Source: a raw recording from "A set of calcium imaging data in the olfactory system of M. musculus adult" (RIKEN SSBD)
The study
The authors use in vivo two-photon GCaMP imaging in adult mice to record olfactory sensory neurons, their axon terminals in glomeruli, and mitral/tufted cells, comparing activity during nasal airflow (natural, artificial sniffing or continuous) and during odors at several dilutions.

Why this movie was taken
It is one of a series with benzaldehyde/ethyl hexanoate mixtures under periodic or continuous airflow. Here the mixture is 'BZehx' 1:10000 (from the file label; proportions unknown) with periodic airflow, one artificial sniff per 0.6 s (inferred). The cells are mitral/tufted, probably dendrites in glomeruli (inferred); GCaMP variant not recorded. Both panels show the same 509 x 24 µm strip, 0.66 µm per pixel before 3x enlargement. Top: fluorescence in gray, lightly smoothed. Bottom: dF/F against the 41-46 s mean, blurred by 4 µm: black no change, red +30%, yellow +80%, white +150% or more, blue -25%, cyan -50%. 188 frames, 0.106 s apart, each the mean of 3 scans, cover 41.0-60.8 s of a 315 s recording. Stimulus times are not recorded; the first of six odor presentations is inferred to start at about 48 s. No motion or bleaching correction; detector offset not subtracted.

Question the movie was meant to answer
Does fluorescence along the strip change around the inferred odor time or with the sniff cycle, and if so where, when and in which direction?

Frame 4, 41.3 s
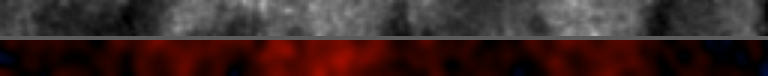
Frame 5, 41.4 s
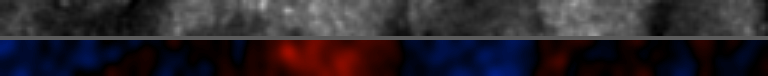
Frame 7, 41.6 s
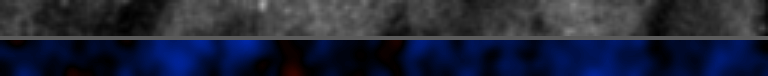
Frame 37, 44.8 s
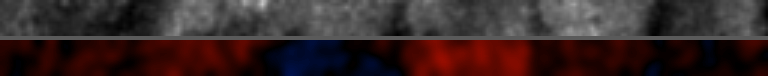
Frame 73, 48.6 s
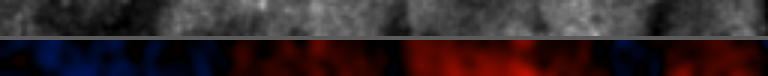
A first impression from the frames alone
Different structures in the middle appear to dominate the odor bursts and the late pulses, and the late pattern resembles the sniff response before odor. Seen: at 48.7-49.5 s the strongest relative rise in the middle is at a spot near its centre, at the upper edge of the strip. From 51.2 to about 55 s the strongest sites are two others: a compact structure toward the far end and a fine process on the other side of the centre. Those two positions also led the pre-odor rise at 41.3-41.4 s. The central spot is again among the leaders at 58.4-59.6 s. The notes say the burst brightened the same structures. That holds for the whole set, but the ranking appears to change. Inference: separate mitral, tufted or other dendrites in one glomerulus may carry fast odor drive and sniff-paced drive, so the late state may be the pre-odor airflow pathway reinstated and enlarged. Two neighbouring glomeruli, or a small focal shift that favours different processes, could also explain it.

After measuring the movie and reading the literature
Different structures lead odor bursts and later activity
In all four recordings of one strip of mouse olfactory bulb, a narrow spot inside one bright region flashed in step with neighbouring regions when odor arrived, while two nearby structures followed that region's own activity before and after.

Not testable here: tracing the column to its cell, a z-stack, the other five presentations, a second field or mouse. The 'airflow pathway' reading met contrary evidence.

The middle of this strip, about 75 um wide, looks like one glomerulus: its left spot and right-hand part fluctuate together between odors (r 0.78-0.94 in 4 of 4 movies). Its parts nevertheless differ in their response to odor.

When odor arrived in the main movie, compact spot A, oblique process C and central spot B all brightened by about 100%. From 51 to 55 s A stood at +86%, C at +53% and B at +31%; B recovered to +42%. So the ranking does change. B itself is two structures about 6 um apart, one burst-favouring.

That burst-favouring spot, part of a narrow column, is the reproducible finding. In 4 of 4 movies a template taken outside the middle, from neighbouring glomeruli, peaks at this place, where it matches better than at least 95 of 96 control windows. It rises within about 0.05 s of the neighbours in 8 of 8 bursts, and before C in 6 of 6 and A in 5 of 6 bursts where the middle responds clearly. Some of these leads are shorter than a frame. In movie 32 it bursts (+44%) while A and C barely change. Outside bursts, however, its raw trace follows the middle, not the neighbours.

Could processing produce this? Each frame averages three scans, lowering time resolution, and smoothing mixes nearby structures; both would blur a split rather than create one at a fixed place. The excerpt holds one odor presentation per movie. Clipping is <=1.4%, lateral shift <=0.23 um. Fine-structure correlations fell somewhat during bursts (0.88-0.96), so slight depth change remains possible but would not explain opposite behaviour within one burst.

The late map resembles the pre-odor map (0.80 against 0.45 for the burst; difference clear in 3 of 4 movies) and beats time-shifted controls in 4 of 4. A simpler method left this unresolved. The same map appears under continuous airflow, and before odor the main movie's middle is only weakly sniff-paced. I therefore read it as the region's own activity pattern, enlarged after BZehx, not as a reinstated airflow pathway.

The column more probably belongs to another glomerulus or a juxtaglomerular cell than to a sister mitral or tufted cell; this is inference. The nearest opened paper, PMC6597857, already shows sister tufted cells differing in timing. What remains is this burst-versus-late split in one field; the source paper could not be read.

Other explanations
1. The column belongs to another glomerulus or a juxtaglomerular cell, about 55% (a form of the leading account). For: neighbour timing in 8 of 8 bursts; it bursts when the middle does not (movie 32). Against: no morphology; flanks on both sides share one signal, so it is not simply a border; no neighbour-like signal outside bursts.
2. Sister mitral and tufted dendrites of one glomerulus, about 25%. For: sister-cell diversity is published; the column leads; outside bursts its raw trace follows the middle. Against: burst timing equals the neighbours'.
3. Focal or lateral shift, about 5%. Non-responding far-left shift was <=0.35 displayed px, 0.23 um; both behaviours occur in one burst. Against this dismissal: fine-structure correlation from pre to burst fell to 0.88-0.96 in other regions versus 0.95-0.98 within pre, so a small depth shift is not strictly excluded.
4. Baseline brightness or colour scaling, about 3%: persists in raw fluorescence after baseline regression.
5. Saturation hiding A's burst, about 2%: <=1.4% of pixels clipped.
6. Pre/late resemblance is only the region's generic activity map, not an airflow pathway, about 65% for that sub-claim. For: same map under continuous airflow; burst map shares it (0.70 with late). Against a fully generic map: movie 32 pre/burst is -0.17.

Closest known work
Nearest opened: PMC6597857 (passages read). Two-photon imaging with artificial inhalation; sister tufted cells of one glomerulus differ in onset (SD 45 ms) and peak time (SD 123 ms). Same: different dynamics among neurons of one glomerulus under paced inhalation. Differs: somata and odor inhalations; the passages read show no split between odor burst and post-odor activity within the neuropil. Left as new: only that split, in one field, and only if the column belongs to the same glomerulus.
PMC5890244 (passages read): sister M72 mitral/tufted cells respond diversely to most ligands. Differs: spikes in awake mice; no dendritic map.
PMC3610170 (passages read): sniff-locked mitral/tufted signals in glomeruli, plus infra-glomerular signals attributed to lateral dendrites. Differs: the glomerulus is the unit.
PMC6397951 and PMC3578271 (abstracts seen, not opened): juxtaglomerular cells of one glomerulus have confined latencies and cluster around it.
PMC13116878 (abstract seen, not opened): glomerulus-specific, partly airflow-evoked basal activity. Differs: between glomeruli.

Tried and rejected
- A peak-minus-trough sniff map without an independent template left pre/late versus pre/burst unresolved and barely above its null.
- Treating the central spot as one structure: it has two parts about 6 um apart.
- A peak search that skipped the left margin was repeated on the whole middle; same place.
- Drift, saturation and baseline brightness: none explains the split; a small depth shift is unlikely, not excluded.
- Onsets of A and C in movie 32 (they barely burst) and of A in movie 31 burst 2 are unreliable or contrary.
- Neighbour-like activity of the column outside bursts: inconclusive to absent.

